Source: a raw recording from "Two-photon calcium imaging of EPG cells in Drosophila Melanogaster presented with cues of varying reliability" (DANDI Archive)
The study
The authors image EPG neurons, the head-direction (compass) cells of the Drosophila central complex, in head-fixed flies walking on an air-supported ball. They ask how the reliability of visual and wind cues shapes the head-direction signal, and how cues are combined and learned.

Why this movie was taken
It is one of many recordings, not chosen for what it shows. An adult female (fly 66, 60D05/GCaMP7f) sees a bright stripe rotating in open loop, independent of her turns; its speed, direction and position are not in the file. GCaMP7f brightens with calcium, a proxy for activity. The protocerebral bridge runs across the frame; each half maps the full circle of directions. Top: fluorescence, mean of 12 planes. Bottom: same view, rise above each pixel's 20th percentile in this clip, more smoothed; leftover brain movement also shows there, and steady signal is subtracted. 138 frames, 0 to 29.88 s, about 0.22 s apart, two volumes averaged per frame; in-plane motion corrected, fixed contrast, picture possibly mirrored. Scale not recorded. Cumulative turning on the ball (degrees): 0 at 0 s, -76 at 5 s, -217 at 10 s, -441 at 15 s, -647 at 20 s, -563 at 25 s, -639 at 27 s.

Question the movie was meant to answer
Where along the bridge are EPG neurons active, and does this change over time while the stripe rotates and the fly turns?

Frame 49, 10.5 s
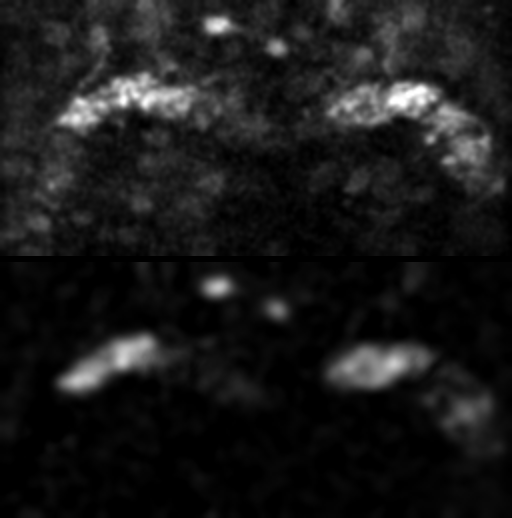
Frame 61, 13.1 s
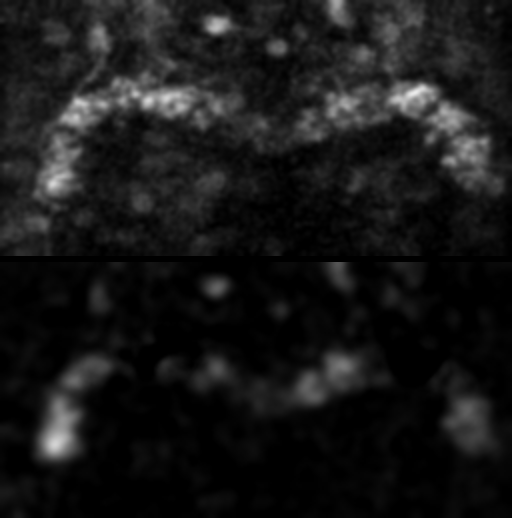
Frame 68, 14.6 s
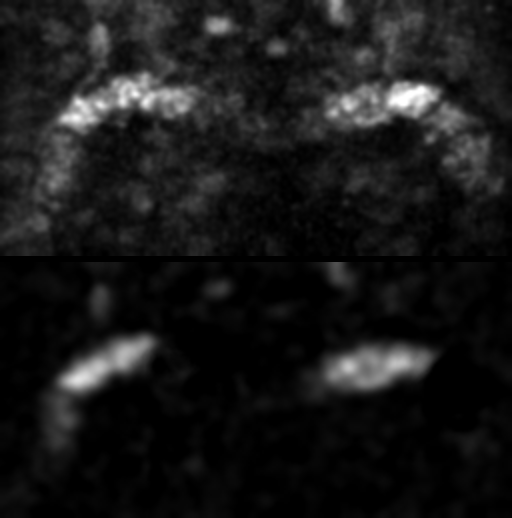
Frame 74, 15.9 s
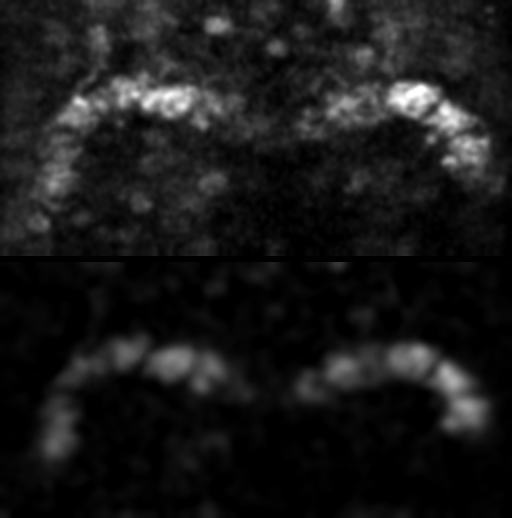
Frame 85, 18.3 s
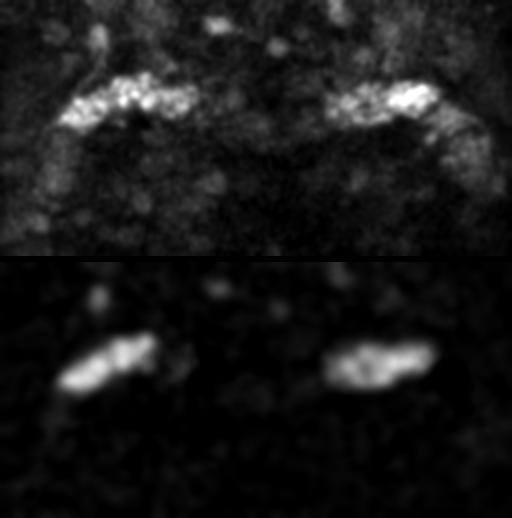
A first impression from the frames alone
Small graded shifts match the sign of her turning, while large fast relocations appear to go against it. Seen in frames with the listed turning: during negative turning at 0-1.5, 18-19 and 26-27 s the bump moves toward the midline on the left and outward on the right, and during positive turning at 19-20 s it moves back. The large relocations at 10.0-10.5 s (102 degrees turned from 10 to 11 s) and 17.4-18.3 s (58 degrees from 17 to 18 s) occur during negative turning, yet by the mid-arm route they run the other way. Established: PEN input shifts the bump by a sign fixed by turn direction. Inference: there may be two kinds of update in one recording, local self-motion steps and larger resets driven by the stripe or by the network. Alternatively, the large moves went the other way round, across the wrap point, and so obeyed self-motion with high gain. The sample is only a few events.

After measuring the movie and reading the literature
Compass bump slides and jumps while stripe rotates
In one walking fly watching a rotating stripe, compass activity made small shifts weakly related to her turning and large jumps that went with or against it about equally often (6 of 11 against), partly in a rhythm that probably comes from the stripe.

What could not be tested comes first: stripe position, full-rate yaw, single volumes and a dark trial are not in the files, so no cause is proven here.

EPG neurons carry the fly's compass as a bump of activity that repeats in each half of the bridge. The stripe rotates regardless of her turns, so vision and self-motion disagree. The first reader proposed that small shifts follow her turning while large relocations oppose it.

I unrolled the bridge and measured bump phase. The halves agree to about 6 degrees and landmarks move by less than a pixel, so brain movement is unlikely to make these moves.

All four listed small shifts are present, 56 to 83 degrees. Over one-second bins without a large step, displacement and yaw correlate at -0.52 (n = 20, p = 0.014; 11 of 13 clear bins agree). This is fragile: a circular-shift null gives p = 0.11, a 5-10% clock error abolishes or reverses it, and four other movies pooled give p = 0.32. Yaw ends at 27 s of a 29.9 s clip, so alignment is uncertain.

The two named large moves are present and leftward while turning is negative. But of 11 large moves with yaw available, 6 oppose the small-shift sign and 5 follow it. Among only the sharpest, 3 of 4 oppose it, which favours the reader but is too few. None of the four other movies shows the split. The wrap side stays low at 10.5 and 17.9 s, against a long-way sweep; 7.0 s is undecided. Averaging two volumes, with slow indicator decay, could make a fast sweep look like two zones lit together.

The simpler account is the stripe. Main-movie activity has a line at 91.5 degrees per second (p = 0.015); one other fly has 93.5, and two other recordings have about 190. That is 4 of 5 open-loop movies; the fifth, from this same fly, is not significant (p = 0.27). At the other fly's frequency, a sinusoid explains 28% of the alternation between zones (p = 0.001): 57% in the first half, 23% in the second, where another rate fits better. That the line is the stripe is inference. Against it, switches are not individually phase-locked, stripe terms explain little bump velocity, and a shuffle test is null. Spontaneous resets under conflict may contribute.

Both ingredients are in print: PMC5440168 describes turn-driven shifts and cites visual resets, and the source paper reports cue conflict and an open-loop figure I could not see. This is ordinary cue conflict in one 30 s clip, partly confirmed as description; the reversed-sign rule is unsupported.

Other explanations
1. Two update rules with opposite sign, the reader's idea: about 5%. For: the two named moves, and 3 of 4 sharp large moves, run the other way. Against: 6 of 11 overall, and 0 of 4 other movies.
2. Large moves took the long way round through the wrap point at high gain: about 5%. Against: it would need roughly 250-300 deg in one or two frames for yaw of 58-150 deg/s, and the wrap side stays low at 10.5 and 17.9 s. Undecided at 7.0 s; a sub-frame passage is not excluded.
3. Spontaneous resets or instability under conflict, unrelated to stripe phase: about 15%. For: broad or double-peaked profiles and low vector strength at 7.0, 10.7-11.1 and 17.0 s; switch times not individually phase-locked. Against: the rhythm at the other fly's frequency (p = 0.001).
4. Artefact of movement, focus or averaging: about 5% for the relocations as a whole. Landmarks shift <1 px and both halves agree. But averaging two volumes, with slow GCaMP7f decay, can itself make a fast sweep look like two zones lit together, and the mean over 12 planes hides depth shifts.
Separately, for the small-shift sign match alone: about 45% that it is chance or clock misalignment (p = 0.11; vanishes or reverses with a 5-10% clock change; pooled others p = 0.32; yaw ends at 27 s of 29.88 s).

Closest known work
Nearest opened: PMC12321575 (source; same dataset and preparation). Same: visual versus self-motion conflict and open-loop stripe rotation. Differs: no event analysis by size and turn sign found. Left as new: only that unproven event-level description.
PMC5440168 (Turner-Evans 2017, opened): P-EN input moves the EPG bump by turn direction; bumps move in parallel through both bridge halves; states that cue jumps can reset the bump, citing Seelig and Jayaraman 2015 and Kim 2017. Differs: mostly darkness, not open-loop rotation.
PMC4704792 (Seelig and Jayaraman 2015): tried, not in the open collection; not read.
PMC5306390 and PMC11365315: seen only as search results, models of landmark locking and of cue conflict.

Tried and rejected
Stripe from light leak in dark background: no 92 deg/s line in the main movie. Velocity regression on the stripe cycle: R2 0.02-0.04. Phase-increment shuffle of the circular spectrum: p = 0.78 in the main movie. Phase-locking of switches: p 0.28-0.36. Per-second bump-yaw correlation without size selection: -0.15 at zero lag, no clear lag. Pooled small shifts in the four other movies: p = 0.32. P values are uncorrected for the number of tests.

